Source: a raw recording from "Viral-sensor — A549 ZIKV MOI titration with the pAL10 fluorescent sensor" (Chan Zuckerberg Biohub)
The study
Live A549 human lung adenocarcinoma cells carrying the pAL10 fluorescent Zika-virus sensor were filmed on a Dragonfly confocal, in one uninfected well and in wells given Zika virus at MOI 0.2, 1 or 5 (16 fields each). The collection belongs to a viral-sensor timelapse effort pairing label-free phase with the sensor readout.

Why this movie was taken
It is one field of well 06, MOI 0.2, the lowest dose; nobody chose it for what it shows. Left: sensor fluorescence (white). Right: label-free phase of the same field, one plane. From general knowledge, not the record, such sensors are anchored in the endoplasmic reticulum and move into the nucleus once the viral protease cuts them. There are 100 frames, 30 min apart, from 0 to 49.5 h after the first frame; time since infection is not recorded. Scale 0.412 µm per pixel. Fluorescence is a projection that may not span the whole cell depth, at fixed contrast with gamma 0.7; the brightest parts can saturate. Bleaching, drift and focus are uncorrected. Fields of one well may overlap, so they are not independent replicates.

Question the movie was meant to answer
Does the sensor's brightness or location within cells change over time at this dose, in which cells and when, and does cell appearance in phase change?

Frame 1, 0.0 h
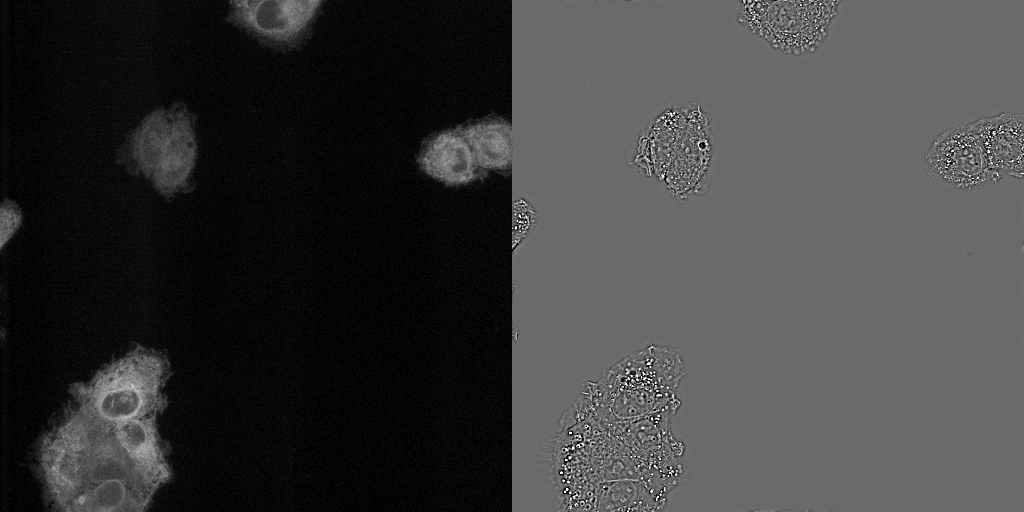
These A549 cells, a lung epithelial line, carry a sensor that probably sits in the ER membrane, where Zika virus translates and processes its polyprotein. In infected cells generally, the viral protease NS2B-NS3 cuts that polyprotein on the cytosolic face of the ER. A sensor cut there should release its fluorescent part into the nucleus, as a published ER-anchored flavivirus reporter does (PMC9640912), so the nucleus-to-cytoplasm balance would report protease activity rather than viral entry. At MOI 0.2, random delivery would infect only about one cell in five initially, leaving neighbours to be infected later by progeny virus.

The sensor now looks mostly uncut. In the lower-left island and the cell at the top edge, it fills a textured cytoplasm and rims the nuclear envelope, which is continuous with the ER, while the nuclear interiors stay darker. The isolated dim body, possibly two overlapping cells, probably expresses less sensor; its nuclear region and one nucleus in the right-hand pair contrast less with the cytoplasm. ER projected over the nucleus could explain this, so I would not call it cleavage.

The cells are sparse, attached and spread, with ruffled margins. Phase resolves nuclear outlines and many cytoplasmic granules, probably lipid droplets and vesicles. No cell is visibly rounded or lysed, though early infection could look identical.

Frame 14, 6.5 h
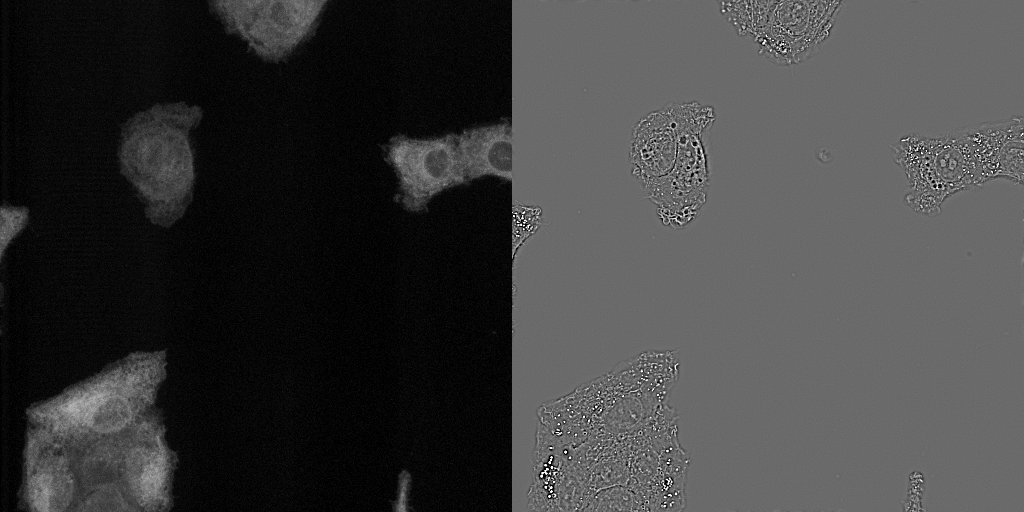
The cells are mainly spreading and crawling, with no convincing evidence of protease activity. The island's upper cell flattens and draws its edge out to a point over the first 3 h, and the right-hand pair extends a ruffled front into open space by 1 h. Thinning of the cytoplasm probably explains some of the pair's dimming, though bleaching could add to it.

In the island's upper cell, the nuclear interior loses much of its contrast with the cytoplasm by 2-3 h, but the envelope rim persists and the nucleus never outshines the surrounding ER. A little cleavage is possible, but flattening or a focus shift explains this as well. The right-hand pair goes the other way, its nuclei standing out darker by 5.5 h, which weakens the case for cleavage there. The island's two flanking cells are bright around their nuclei, where released sensor and thick ER cannot be separated.

The isolated dim body is a pair of closely pressed cells: phase shows a boundary between two nuclei by 2 h, and that boundary turns as the two circle each other. Both hold prominent vacuoles or droplets and remain attached, and neither nucleus outshines its cytoplasm. A thin cell or protrusion enters from below.

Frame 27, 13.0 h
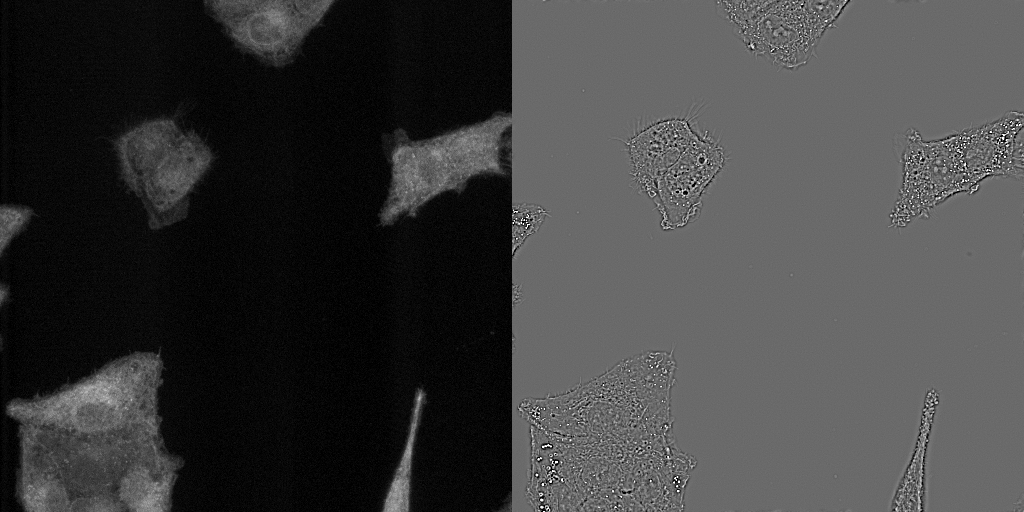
The cell at the top edge divides, the first visible proliferation in the field. At 8 h it is a rounded body in which the sensor is excluded from a central patch, probably condensed chromosomes, and by 8.5 h daughter cells are separating and respreading. The briefly bright nucleus at 9-10 h is therefore probably a thick, newly re-formed daughter and not evidence of cleavage; it later darkens again inside a rim.

In the right-hand pair, the contrast between nuclei and cytoplasm swings from frame to frame: the left nucleus is dark at 6.5 h, faint at 8 h, clearly dark at 9.5 h, faint by 11 h, and hardly stands out at 13 h, although phase still resolves the nuclear outlines. Early NS2B-NS3 cleavage could raise nuclear sensor, but such reversals within an hour or two suit ER moving over the nucleus or a shifting focal plane better, and neither nucleus clearly outshines its cytoplasm.

The island's upper cell argues against cleavage there: its nuclear interior is again distinctly darker, inside an intact envelope rim.

The cells remain motile. The thin cell below extends, withdraws almost completely by 11 h, then re-extends. The upper-left pair keeps its boundary and mainly cytoplasmic sensor, with retraction fibres marking its shifting edges. I see no death or lysis.

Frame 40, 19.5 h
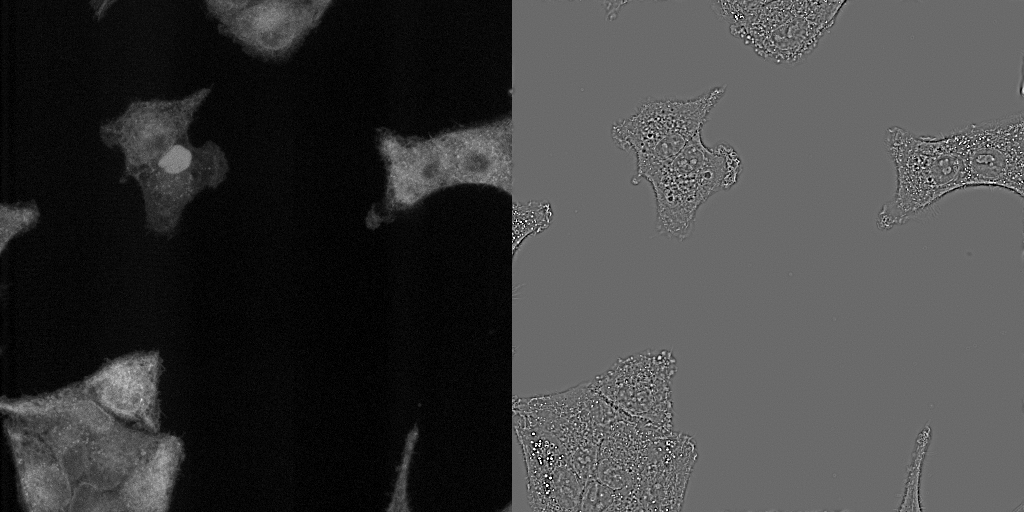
The lower cell of the upper-left pair now gives the first convincing sign of viral protease activity: its sensor has moved into the nucleus. At 16-16.5 h the nucleus is only moderately brighter than the dense cytoplasm around it; by 17.5 h it is a smooth, sharply bounded bright body, brighter still at 19.5 h, while its cytoplasm dims. ER lying over the nucleus would not produce this redistribution. NS2B-NS3 has probably accumulated enough to cut much of the ER-held sensor, whose released part is then imported. Phase shows the cell attached, ruffling and vacuolated as before, so death is an unlikely cause. Its partner keeps cytoplasmic sensor, as expected if infection is cell by cell.

The island is proliferating. Its dim central cell rounds at 14 h with sensor excluded from its chromosomes and is two cells by 14.5 h. The upper cell follows: at 18 h it is round on retraction fibres, with ER-held sensor gathered in a bright ring around a dark centre, and by 18.5 h two daughters lie on either side of a gap that largely closes by 19.5 h. The outer daughter's brightening probably reflects thickness after mitosis, since an ER-like rim surrounds its re-formed nucleus. None of these daughters gains a bright nucleus, so division alone does not produce the signal.

The right-hand pair's nuclei are clearly dark at 16.5 h and still darker than cytoplasm at 19.5 h.

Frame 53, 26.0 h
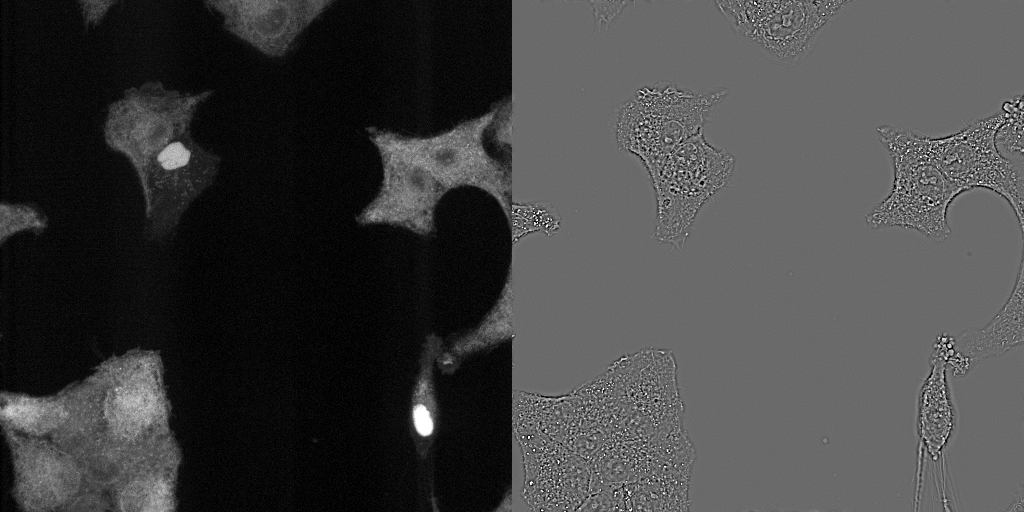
A second cell now shows the nuclear sensor expected from protease activity: it crawls into view from below with its nucleus already far brighter than its cytoplasm. It arrives alongside the slender process seen earlier, as a second, broader ruffle from 21.5-22 h, so that process may have belonged to another cell. Its bright nucleus reaches the field edge by 22.5-23 h behind a spreading lamellipodium, then advances, leaving retraction fibres by 26 h. Cleavage therefore began out of view and cannot be timed, and saturation prevents measuring its extent. Bright cytoplasmic puncta are perhaps uncut sensor in clustered ER or vesicles.

The first positive cell's nucleus brightens further while its cytoplasm stays dim and speckled, so release and import probably continue. Both positive cells remain attached and motile, so protease activity precedes any visible cytopathic damage.

The right-hand pair keeps darker nuclei. The island closes the gap between its newest daughters, but broad, soft-edged brightening over several nuclei is ambiguous: cell thickening or early cleavage could explain it.

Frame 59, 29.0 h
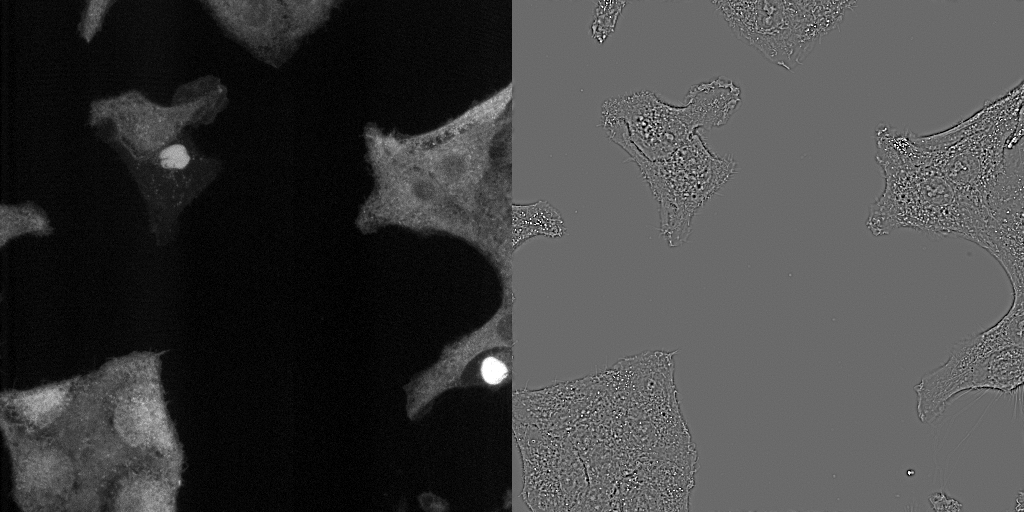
The second protease-positive cell stays fully mobile: its sensor remains concentrated in the nucleus while the cell changes from a stretched migrating form to a spread one. It meets the neighbour's protrusion at 26 h, shortens by 26.5 h, and by 27 h has turned and spread along that neighbour's flank, trailing retraction fibres, before sliding toward the field edge. Its nucleus goes from a narrow ellipse to a larger, rounder body by 27.5-28 h, probably because spreading relaxes the squeeze on it, so the larger bright area is not evidence of more cleavage. The grape-like blebs at its tip disappear within an hour, which argues against dying.

The neighbour keeps cytoplasmic sensor and shows a dark nucleus at 29 h despite hours of contact. Any virus passed to it would not be expected to register so soon.

The first positive cell stays nuclear-bright, its nucleus now notched, while its partner ruffles with cytoplasmic sensor. The right-hand pair's nuclei remain darker, and the island is still ambiguous. I see no new positive cell.

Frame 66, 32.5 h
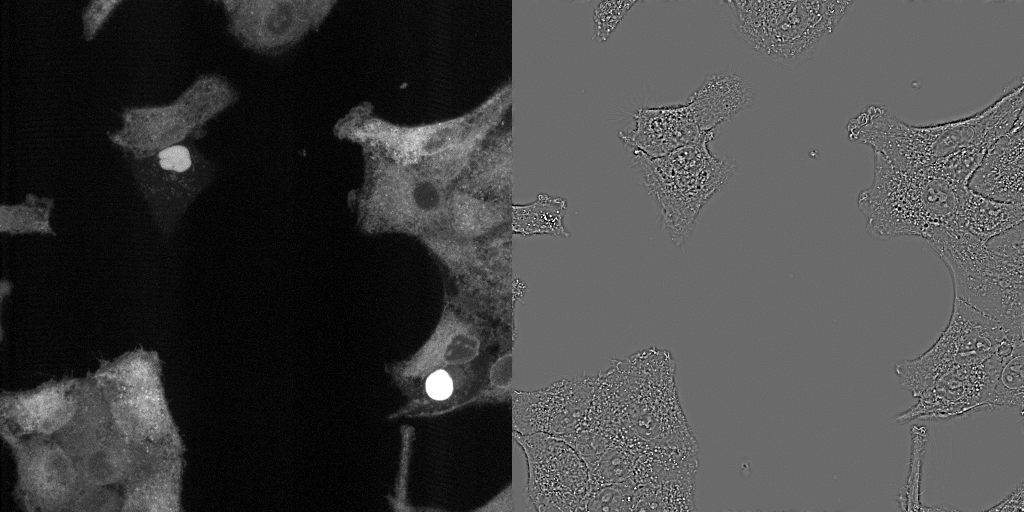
Protease activity still looks confined to the two known cells, and contact has not visibly spread it. The second positive cell slides back along its neighbour's flank, pushes out a lamellipodium by 31 h and spreads again; its nucleus is compact at 30-31 h and round by 31.5 h. As before, that shape change tracks crawling and does not measure cleavage.

The neighbour withdraws its long process by 31 h and thickens. Its nucleus nearly matches the cytoplasm at 31-32 h, but by 32.5 h irregular dark areas appear inside a sharp envelope rim, so most of its sensor is probably still ER-held.

In the right-hand group, one cell of the original pair divides. At 30.5 h its round nucleus has given way to an irregular dark patch that excludes sensor, probably condensed chromosomes, and at 31 h two compact bright bodies lie apart from each other, the lower one rounded in phase. Those bodies are most likely thick daughter cells, so their brightness is poor evidence for cleavage. The other cell of the pair keeps a dark nucleus, and more cells crowd in around them.

The top cell's nucleus now shows a rim, and one island nucleus is darker than its surroundings, which weakens the case for cleavage in those two. The first positive cell stays attached, its nucleus steadily bright.

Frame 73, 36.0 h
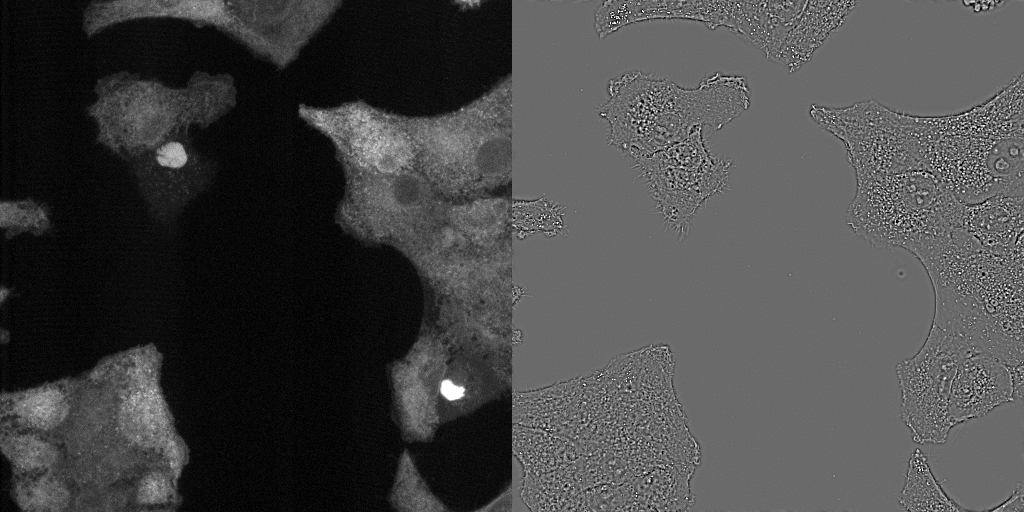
The second positive cell's nucleus is reshaped while its protease signal persists. It goes from round at 33 h to kidney-shaped by 34 h and stays indented at 36 h, although the cell is now spread rather than stretched, so migration alone explains this less well. In other work, Zika replication vesicles cluster on one side of the nucleus in A549 cells (PMC13288479). Such a cluster may be pressing on the nucleus here, but it is unlabelled and a local squeeze could do the same. The first positive cell's nucleus, notched since 29 h, fits this pattern. Both cells remain attached.

The island keeps proliferating. One cell is a rounded sphere at 33 h and two cells separated by a cleft at 33.5 h; another rounds at the lower edge by 34.5-35 h and is respreading by 36 h, probably also after division. The compact bright bodies left at both places are most likely thick daughter cells, since nothing yet shows sensor concentrated in their nuclei alone.

The right-hand group keeps two clearly dark nuclei, and the lower daughter of the 30.5-31 h division has not brightened steadily, so cleavage is unlikely there. The neighbour's envelope rim persists to at least 35.5 h.

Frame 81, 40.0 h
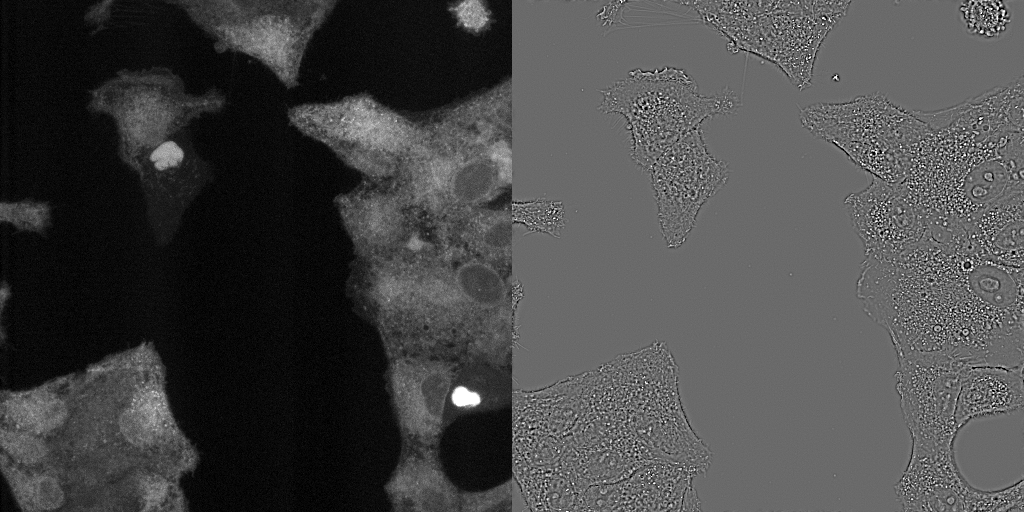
A cell at the free edge of the right-hand group divides, so cells lacking the protease signal are still proliferating beside an infected one. Its nucleus is clearly dark at 36.5 h. By 37.5 h the cell has rounded on retraction fibres, with sensor excluded from an irregular central region, probably condensed chromosomes. Two daughters are present at 38 h and have respread by 39.5-40 h. Their nuclei briefly contrast little with the cytoplasm, probably because the cells are thick and the envelope is re-forming, so this is not evidence of cleavage.

The island's compact bright bodies fade and broaden by 40 h, which favours cell thickness over released sensor there.

Both positive nuclei stay bright and indented, the second now bilobed, and both cells remain attached. The second cell's neighbour still shows a darker, rimmed nucleus. One upper nucleus in the group loses some contrast, but within earlier fluctuations.

A rounded, knobbly cell near the top stays rounded for hours, too long for typical mitosis. It may be dying, but its sensor gives no sign of infection.

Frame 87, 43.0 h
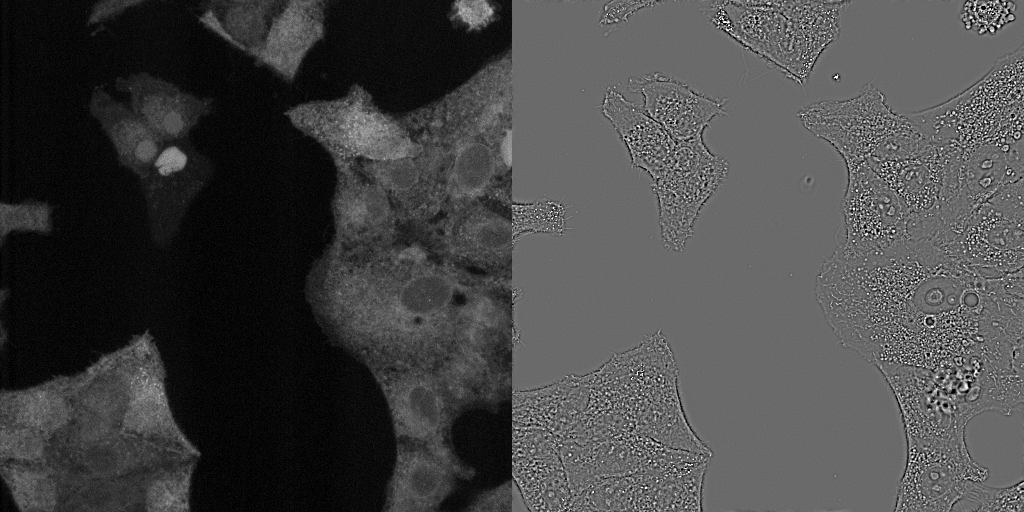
The second positive cell dies, the first visible death of a cell with protease activity, at least 18 h after its nuclear signal came into view. Its nucleus changes from bilobed to broader at 40.5 h, then shrinks to a compact sphere by 41 h as the cell rounds and blebs. By 41.5 h the sensor is gone, leaving a cluster of blebs in phase. Nuclear condensation suggests apoptosis; the abrupt loss probably means that membranes ruptured and soluble sensor leaked out. Infection is the likely cause, but one death cannot prove it. The flanking neighbour keeps a dark, rimmed nucleus.

The first positive cell stays attached and bright while its partner begins to convert and then divides. The partner's nucleus, still darker than its cytoplasm at 39 h, is smooth and at least as bright as the cytoplasm by 40.5-41 h. The cell rounds at 41.5 h, with sensor excluded from its chromosomes, has separated into two daughters by 42 h and respreads by 43 h with compact nuclei already brighter than their cytoplasm. Cleavage therefore probably began in the mother, and the daughters re-imported the released sensor as their envelopes re-formed, although post-mitotic thickness could still exaggerate the contrast.

The two daughters of the right-hand division at 37.5-38 h have visible nuclei by 42.5-43 h that are about as bright as their cytoplasm or slightly darker.

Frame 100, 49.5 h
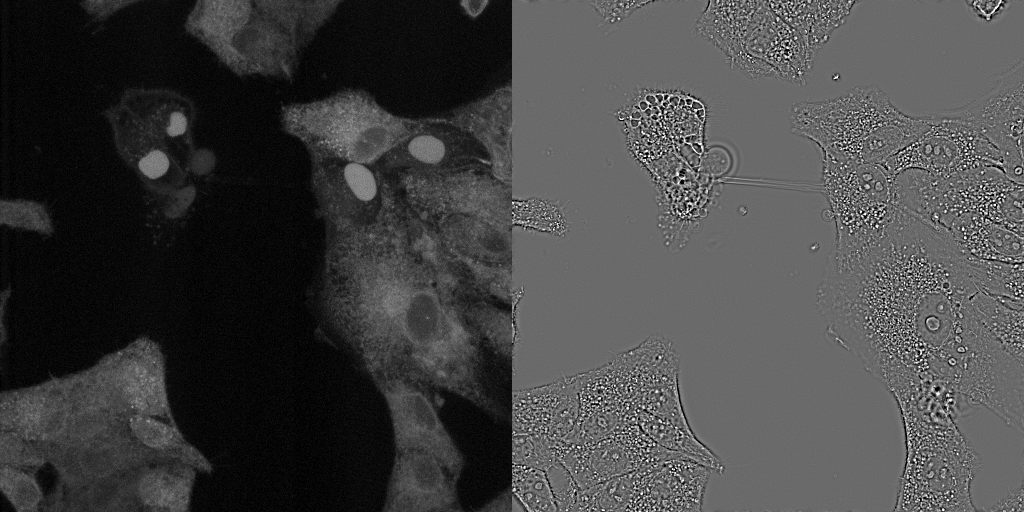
Protease activity appears in a second wave while the first positive cell dies. In the right-hand group, the two nuclei that convert belong to the sister cells born at 37.5-38 h, which stay in view throughout. Their nuclei are no brighter than cytoplasm at 43.5 h, about 1.1-1.2 times as bright at 44 h, 1.4-1.6 times at 45 h and at least 4 times by 49.5 h, with depleted cytoplasm around them. Phase shows both cells still flat and intact. Because their mother's nucleus was clearly dark, they probably inherited an early infection, though simultaneous infection of adjacent sisters is possible. The brightly expressing cell touching them keeps a darker, rimmed nucleus, so contact alone does not predict cleavage.

The partner's daughters also keep brightening in the nucleus long after respreading, so that signal reflects cleavage. By 47.5 h large vacuoles fill their cytoplasm, probably swollen ER as reported in other Zika-infected cells (PMC9555206), and their nuclei later become indented.

The first positive cell, vacuolated beside its nucleus from 44.5 h, rounds at 46.5 h as nuclear sensor floods the whole cell without obvious loss. Its nuclear barrier has failed while the plasma membrane still holds, about 29 h after conversion. Ballooning follows by 48 h and fluorescence then falls. Strands join this cluster to the right-hand group by 47.5 h, after cleavage had begun there.

One island cell, with sensor in bright clumps, rounds at 47.5-48 h and probably divides; its neighbours' nuclei remain unconverted or ambiguous.

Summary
These A549 cells hold the sensor in an ER-like cytoplasmic network until the Zika protease NS2B-NS3 probably cuts it, and the released part gathers in the nucleus. For the first 16 h the cells crawl, spread and divide with the sensor mainly cytoplasmic. By 17.5 h one cell of the upper-left pair turns nuclear-bright while its partner does not. A second cell, already positive, crawls in by 23 h. Both stay attached for many hours, their nuclei becoming indented, while unconverted cells keep dividing in the island and the right-hand group. The second positive cell condenses, blebs and loses its signal by 41.5 h.

A later wave follows in two pairs of sister cells. The first cell's partner starts to convert at about 40.5 h and divides by 42 h; both daughters stay nuclear-bright and become heavily vacuolated by 47.5 h. The daughters of a right-hand cell that divided at 37.5-38 h both convert from about 44 h. The first positive cell rounds at 46.5 h, its nuclear sensor spilling through the cell before it balloons. The delay fits spread by progeny virus, but transmission was not seen.

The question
This movie answers it partly. Location changes clearly, cell by cell: in one cell by 17.5 h (obvious at 19.5 h), in an incoming cell before 23 h, in the partner and its two daughters from 40.5-43 h, and in two right-hand sisters from 44 h (all four late nuclei at 49.5 h). Most other cells keep cytoplasmic sensor; some thick island cells stay ambiguous, though several of their bright bodies are recently divided cells. Two uninfected fields filmed the same way showed no comparable nuclear-bright cells in the frames sampled, including after division, which supports reading the signal as infection-dependent. Whole-cell brightness is unreliable because thickness, bleaching and saturation affect it. Phase changes come late: blebbing at 41-41.5 h, vacuoles from 44.5 h, rounding and ballooning from 46.5 h, and no obvious change at conversion. With no infection time and no viral stain, timing after infection remains unknown, infection of each cell is unproven, and one field cannot show dose dependence.

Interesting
1. Positive nuclei become indented (29-40 h), and the partner's daughters' nuclei follow. A one-sided cluster of replication vesicles, known in infected A549 cells (PMC13288479), may press on them. I am moderately sure of the association and unsure of the cause, since crawling also reshapes nuclei. Test: image an ER marker and stain double-stranded RNA or NS3, comparing with uninfected crawling cells.

2. All four late conversions are in sister pairs. One mother's nucleus began to brighten before mitosis; the other mother's was dark, and her daughters converted together about 6 h after division. Inherited infection is the simplest guess, with adjacent sisters infected together as the alternative. Envelope breakdown alone is unlikely, because daughters elsewhere in the field did not convert. Test: track many lineages and compare conversion times of sisters, unrelated neighbours and cells with an uncleavable sensor.

3. The partner's daughters vacuolate about 5-7 h after conversion, whereas the first cell stayed attached for about 29 h, so nuclear signal poorly predicts time to damage. The two deaths also differ: one nucleus condensed, while the other released its sensor into a still-intact cell. The contrasts are clear but rest on few cells; viral load or sensor sensitivity might explain the timing. Test: follow many cells with nuclear-envelope, ER and death markers, then stain viral RNA.

